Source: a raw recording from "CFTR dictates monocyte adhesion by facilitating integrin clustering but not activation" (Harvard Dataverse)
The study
The authors ask what role CFTR, the protein mutated in cystic fibrosis, plays in monocyte adhesion and in the integrins that mediate it. Flow-chamber recordings were made on three days, with or without the chemokine CCL2 and with 0, 10 or 50 µM CFTR inhibitor.

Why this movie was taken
It is one of many fields collected to compare monocyte behaviour under flow between conditions. This one has CCL2 and no inhibitor; nothing is recorded as added during the movie. Monocyte source is not recorded for this assay (human blood monocytes elsewhere in the study). The paper describes a chamber coated with P-selectin and ICAM-1. Greyscale is transmitted light with DIC-like relief; nothing is fluorescently labelled, so integrins cannot be seen. Single panel, 512 x 512 px, about 0.97 µm per pixel (inferred). Flow runs right to left (inferred); dark bands at top and bottom appear to be channel walls. 30 raw frames, 0.1 s apart (inferred), 0 to 2.9 s, no registration. Shear stress and time since perfusion began are unknown; cell density varies between fields. "Adherence" names the assay, not each cell's behaviour.

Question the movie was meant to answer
How do individual monocytes in this field behave under flow over about 3 s, and does behaviour differ between cells?

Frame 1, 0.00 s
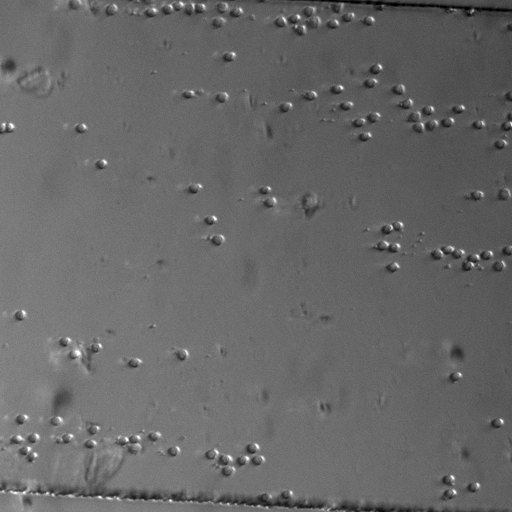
Monocytes in this chamber are being asked to stop out of a moving stream, the first step by which they leave blood at an inflamed vessel wall. The floor imitates that wall. From other work, P-selectin catches PSGL-1 on the monocyte in brief, force-loaded bonds that allow tethering and rolling. CCL2 signals through CCR2 to shift integrins, chiefly LFA-1 and Mac-1, from bent, weakly binding forms to extended, high-affinity ones, which grip ICAM-1 and can turn rolling into arrest. The study asks whether CFTR affects this integrin step; this field supplies the uninhibited, CCL2-treated behaviour.

At the outset, dozens of cells about 10 µm across lie in sharp focus near the floor. They are still compact and round, without the broad, flattened outline of a spread cell, so any firm adhesion has not visibly progressed to spreading. Many sit in loose groups or short rows, others alone. The grouping could reflect bound cells helping to capture passing ones, uneven coating or uneven delivery by the flow. Small granules beside some cells may be platelets or fragments.

Proximity to the floor does not prove adhesion: one frame cannot separate arrested cells from rolling or drifting ones. Displacement along the flow over the next 3 s will test that.

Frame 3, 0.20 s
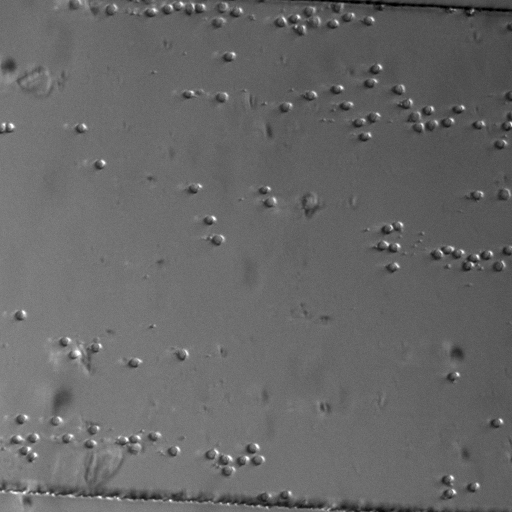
The monocyte population is already splitting into two behaviours: most cells hold their place against the flow, while a few creep downstream. The clearest mover is the lone cell in the sparse lower part of the field, which advances about 2 µm in 0.2 s, roughly 10 µm/s. The cell just below the far-left pair follows with about 1.5 µm, and a few near the lower wall shift about 1 µm or less.

The movers' slow progress fits rolling, with P-selectin bonds probably forming at the leading edge as those behind break. A faint blurred streak crossing the upper field at 0.1 s, probably a free cell, travels at roughly 3 mm/s, so even the fastest mover is held back several hundredfold. Flow also strips a platelet-sized particle from the downstream flank of a monocyte in the far-left cluster near the lower wall; at 0.2 s it is in flight toward the next monocyte, which holds.

The stationary cells, both grouped and alone, could be held by CCL2-activated integrins on ICAM-1, but a rolling cell pausing between bond ruptures would look identical over so short a time. Their arrest therefore remains provisional.

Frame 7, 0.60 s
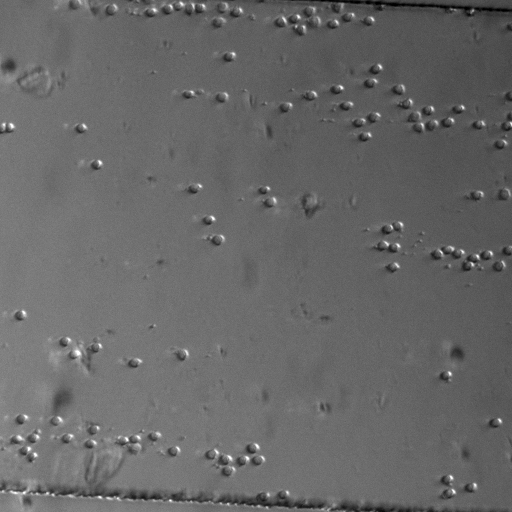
The rolling monocytes are moving at different speeds, and the fastest breaks its creep with a sudden jump. The lone lower-field cell travels about 7 µm downstream in 0.4 s: it advances about 1 µm per 0.1 s until 0.4 s, jumps about 5 µm within the next 0.1 s, then slows to about 0.6 µm. Probably a load-bearing bond or stretched tether, perhaps P-selectin-PSGL-1, failed and others caught the cell. In neutrophils on P-selectin, breakage of a single tether gives such a microjump (PMC4928115). A small knob on its edge ends up on the trailing side, as expected if the cell turns as it advances, though this is not proof.

The cell just below the far-left pair creeps about 3 µm, and two cells at the lower wall move 2-2.5 µm. In the far-left cluster, the drifting particle is caught by 0.3 s on the upstream edge of the next monocyte, some 20 µm from where it let go. The monocyte that catches it does not shift, so bound cells can trap passing material.

Most others, in rows or alone, hold their positions over the same interval, favouring arrest, probably through integrins, though longer immobility is needed to show it is firm.

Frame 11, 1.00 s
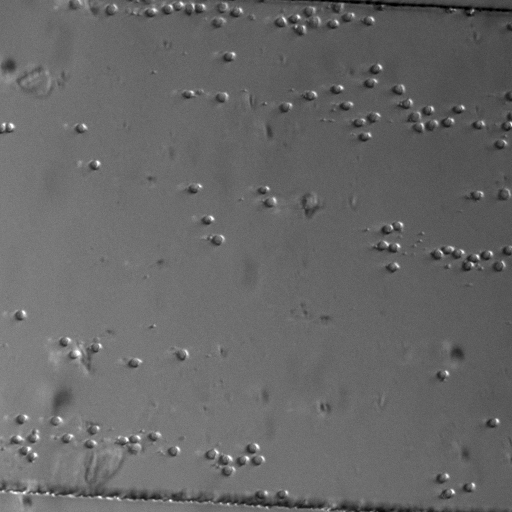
The monocytes on this surface still split into rollers and holders, and the lone cell's rolling is now smoother. It advances nearly 3 µm in 0.4 s, about 0.7 µm per 0.1 s with no repeat of its jump. Its bonds are probably being replaced about as fast as they fail. Its small knob shifts from the trailing side toward the flank, again suggestive of rotation without proving it.

Among three cells near the lower wall's upstream end, one that had hardly moved now creeps about 4 µm while its close neighbour slips less than 1 µm. Because the two share nearly the same flow, they probably differ in attachment, through bond number, integrin activation or the patch of coating beneath them. The third of the group and the cell below the far-left pair each slip about 2 µm. Two neighbours pressed against the lower wall farther downstream also creep, by about 1 µm each.

About 90% of the cells show no measurable displacement after a full second, whereas even the slowest mover has slipped more than 1 µm. That gap strengthens the case for arrest, though the integrins themselves remain unseen.

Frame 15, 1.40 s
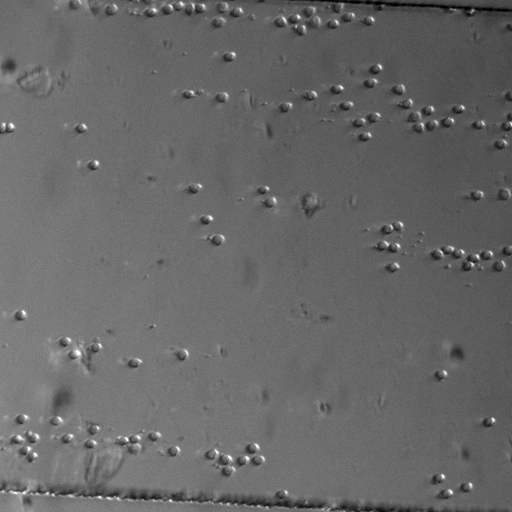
A monocyte lets go of the surface in this interval, after loosening first. The downstream member of the pair against the lower wall had already crept about 3 µm by 1.0 s, then speeds up to roughly 10 µm/s, edging away from the wall, and is gone by 1.3 s. It streaks downstream parallel to the wall at about 1 mm/s, still in focus and without re-stopping. Probably each lost bond loaded the rest until all failed. A fainter, faster body passes along the same line in the same tenth of a second, so a nudge cannot be excluded, but the acceleration began earlier. The neighbour stays, slipping only about 0.4 µm, so the pair differed in attachment or local force.

The rollers also trade speeds. The lone lower-field cell nearly stalls, advancing under 2 µm in 0.4 s, whereas the isolated cell upstream of it covers nearly 4 µm, mostly between 1.1 and 1.3 s. The three cells near the wall's upstream end all move, by about 4, 3 and 2 µm. Such switching suits small, fluctuating numbers of bonds better than fixed "fast" and "slow" cells.

Most others show no measurable slip, consistent with integrin-mediated arrest. The released cell was a creeper, not one of these holders.

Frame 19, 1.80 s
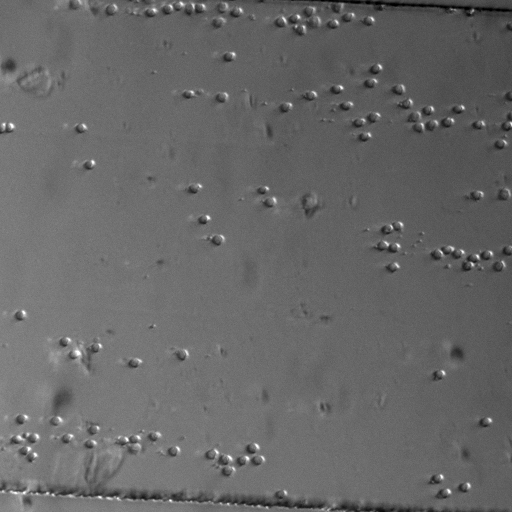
The attached monocytes all stay attached through this interval, with no clear new release or capture, while a minority keep slipping downstream. The cell that had just let go is swept out of view by 1.5 s. From 1.5 to 1.8 s several more streaks, probably free cells, cross at about 3 mm/s without being caught, so flow continues and the stationary cells really are resisting it.

The cell below the far-left pair now moves fastest, about 4 µm in 0.4 s: it hardly moves until 1.5 s, then advances roughly 1-2 µm per 0.1 s. Probably a few restraining bonds failed and short-lived ones took over, a brake rather than an anchor. The lone lower-field cell stays slow, just under 2 µm, the cell upstream of it covers about 3 µm, and the three near the wall's upstream end slow to 1.5-2 µm each.

A mid-field monocyte also creeps about 2 µm in small steps while its nearest neighbour stays put. Such close cells probably feel similar shear, so differing bonds, integrin activation or local coating are likelier causes than flow alone.

Most cells have now held for 1.8 s and remain round, consistent with integrin-mediated arrest before any visible spreading.

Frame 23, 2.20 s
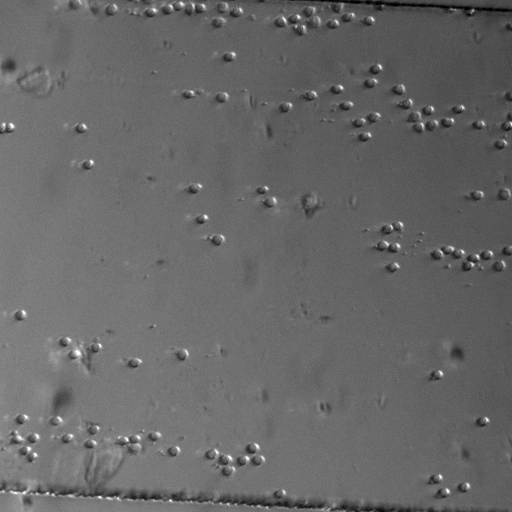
The rolling monocytes converge on a slow, fairly steady creep, their attachments probably turning over without large failures. The lone lower-field cell and the one upstream of it each advance about 2.5 µm in 0.4 s with no large jump. The lone cell's knob, earlier trailing and then on the flank, now lies toward its leading edge, strengthening the case that it rotates as it rolls rather than slides.

The cell below the far-left pair slows to just over 1 µm, showing that its earlier burst was temporary. The creeping mid-field monocyte continues by about 2 µm, and the three near the wall's upstream end advance only about 1 µm each.

In the far-left cluster near the lower wall, the platelet-sized particle has worked around the monocyte that caught it and, between 2.0 and 2.1 s, hops about 11 µm to the next monocyte downstream. Both monocytes stay put, so the particle's grip fails and re-forms where theirs does not. A streak, probably a free cell, entering at 2.1 s crosses at about 3 mm/s, so the flow they resist has not stopped. Most others have now held for 2.2 s, still round, consistent with integrin-mediated arrest.

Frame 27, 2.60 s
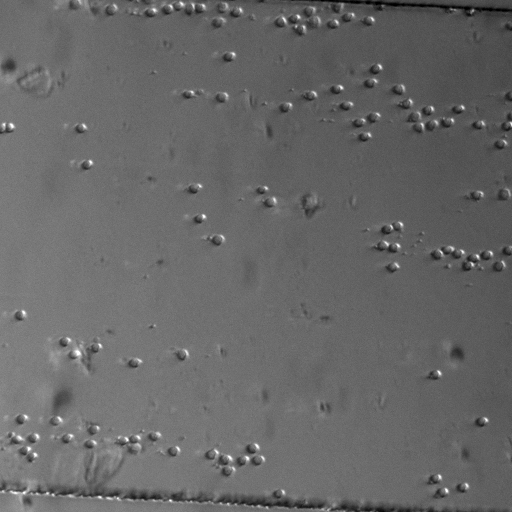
The rolling monocytes mostly slow further but do not let go, so their attachments are probably turning over with little net slip. The lone lower-field cell and the one below the far-left pair each advance only about 1-1.5 µm in 0.4 s, the isolated cell upstream about 1 µm or less, and the three near the wall's upstream end about 1 µm. Growing integrin engagement could add drag: intermediate-affinity LFA-1 supports slow leukocyte rolling (PMC8417109). Chance pausing fits too, since these cells have slowed and recovered before.

A lull in flow is unlikely. A streak, probably a free cell, crosses the field at 2.4-2.5 s at about 3.3 mm/s, no slower than those seen earlier, and the mid-field creeper keeps its pace, about 2 µm in small steps, beside a neighbour that still holds. The small particle in the far-left cluster moves only about 4 µm around the monocyte it has reached, as expected if it is bound to the cell rather than carried freely. Most monocytes have now held for 2.6 s, still round, strengthening the case for arrest.

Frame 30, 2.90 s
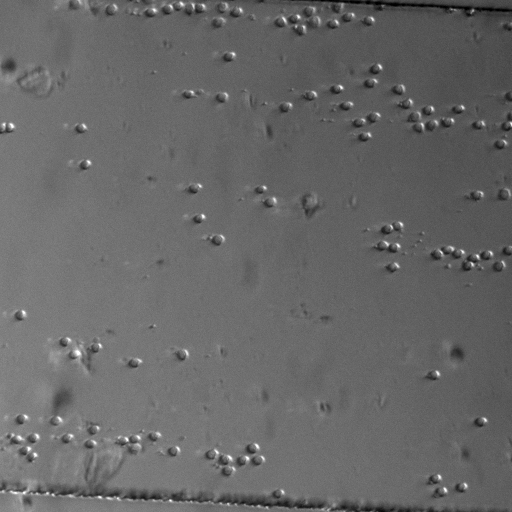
The monocytes end the recording with the same division of behaviour: a minority still creeps and most hold, with no clear release or capture in this interval. The lone lower-field cell and the cell below the far-left pair each slip about 1.5-2 µm in 0.3 s in small steps, whereas the mid-field creeper slows to about 0.6 µm. Two of the three near the wall's upstream end advance 1-1.5 µm and the third almost stops. A mid-field cell that had barely slipped now moves about 1.3 µm while the cell beside it holds. Renewed creep means the general slowing has not become arrest; weak or partly activated integrin bonds could add drag, but so could selectin bonds alone. A streak, probably a free cell, sweeps along the lower wall at about 2.3 mm/s, passing the wall cell without dislodging it.

Over the whole movie, the lone cell travels roughly 21 µm, averaging about 7 µm/s despite its jump and slow spells, with its knob still toward the leading edge. Most cells hold for 2.9 s and stay round, as expected of CCL2-supported integrin arrest before spreading. However, unlabelled cells leave the bond type unproven, and 3 s leaves its durability open.

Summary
Monocytes settle on this inflamed-wall mimic through two linked systems. From other work, P-selectin binds PSGL-1 in brief bonds that support rolling, while CCL2 activates integrins that grip ICAM-1 and bring cells to arrest. This field catches a population already at the surface, under continuing flow: faint streaks, probably free cells, cross at about 2-3 mm/s throughout, and none is seen to be captured.

About 100 cells are in view, and roughly 90% hold within 0.3 µm from 0 to 2.9 s. Nine creep downstream by about 4-21 µm and a tenth lets go. The fastest, the lone lower-field cell, creeps at about 10 µm/s, jumps about 5 µm between 0.4 and 0.5 s, nearly stalls by 1.4 s, then creeps on. Others surge and slow at different times, as expected when a few bonds carry the load.

One cell at the lower wall creeps about 5 µm, speeds up, detaches between 1.2 and 1.3 s and is carried off at about 1 mm/s. Its neighbour stays while slipping about 7-8 µm overall. Rolling slowed between 2.2 and 2.6 s, with no sign of a lull in flow, then partly recovered, and no cell visibly spread.

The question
The movie answers this well for 3 s. Behaviour clearly differs between cells: comparing 0.00 with 2.90 s, most monocytes do not move measurably, while a minority move at averages of about 1.3-7 µm/s, with no cell measured in between. The lone cell (about 21 µm), the isolated cell upstream of it (about 16 µm) and the cell below the far-left pair (about 16 µm) show this best. The 0.00-0.60 s frames show the jump, and one wall cell seen at 0.60 s is missing by 1.40 s.

Three seconds cannot establish durable arrest, and unlabelled cells do not reveal which bonds hold them. This field alone cannot show what CCL2 does, but two fields from the same day without CCL2 look very different: about 97% of their cells slip more than 2 µm in 2.9 s (median about 6 µm). A second CCL2 field again has about 90% slipping less than 2 µm. That supports CCL2-driven arrest, although density differs and time under flow is unknown. The inhibitor fields were not compared, so nothing here bears on CFTR.

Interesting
1. Close neighbours behave differently. The mid-field creeper moves about 11 µm while the cell just below it holds (0.00-2.90 s). Cell-to-cell variation in integrin activation is possible, or in integrin clustering, which CCL2 signalling controls separately (PMC13685610), as is uneven coating. I am confident of the difference, not the cause. Active-integrin reporter antibodies, imaging of clusters, and labelled ICAM-1 and P-selectin would help separate these.

2. The wall cell that vanished loosened first. It slipped at about 3 µm/s until 1.0 s, then at about 10 µm/s before release, as if its remaining bonds took more load. A fainter free body passed along the same line as it left, so a nudge is possible, though the speeding up came earlier. This is one event, so confidence in the cause is low. Tracking many detachments at higher frame rates would test it.

3. A platelet-sized particle passes from monocyte to monocyte in the far-left cluster. It leaves one cell after 0.1 s, is caught by the next by 0.3 s, works around it, and hops to a third between 2.0 and 2.1 s, nearly 50 µm in all, while all three monocytes hold. A platelet could bind PSGL-1 through its own P-selectin, but a fragment is equally possible. CD41 labelling and platelet depletion would test this.

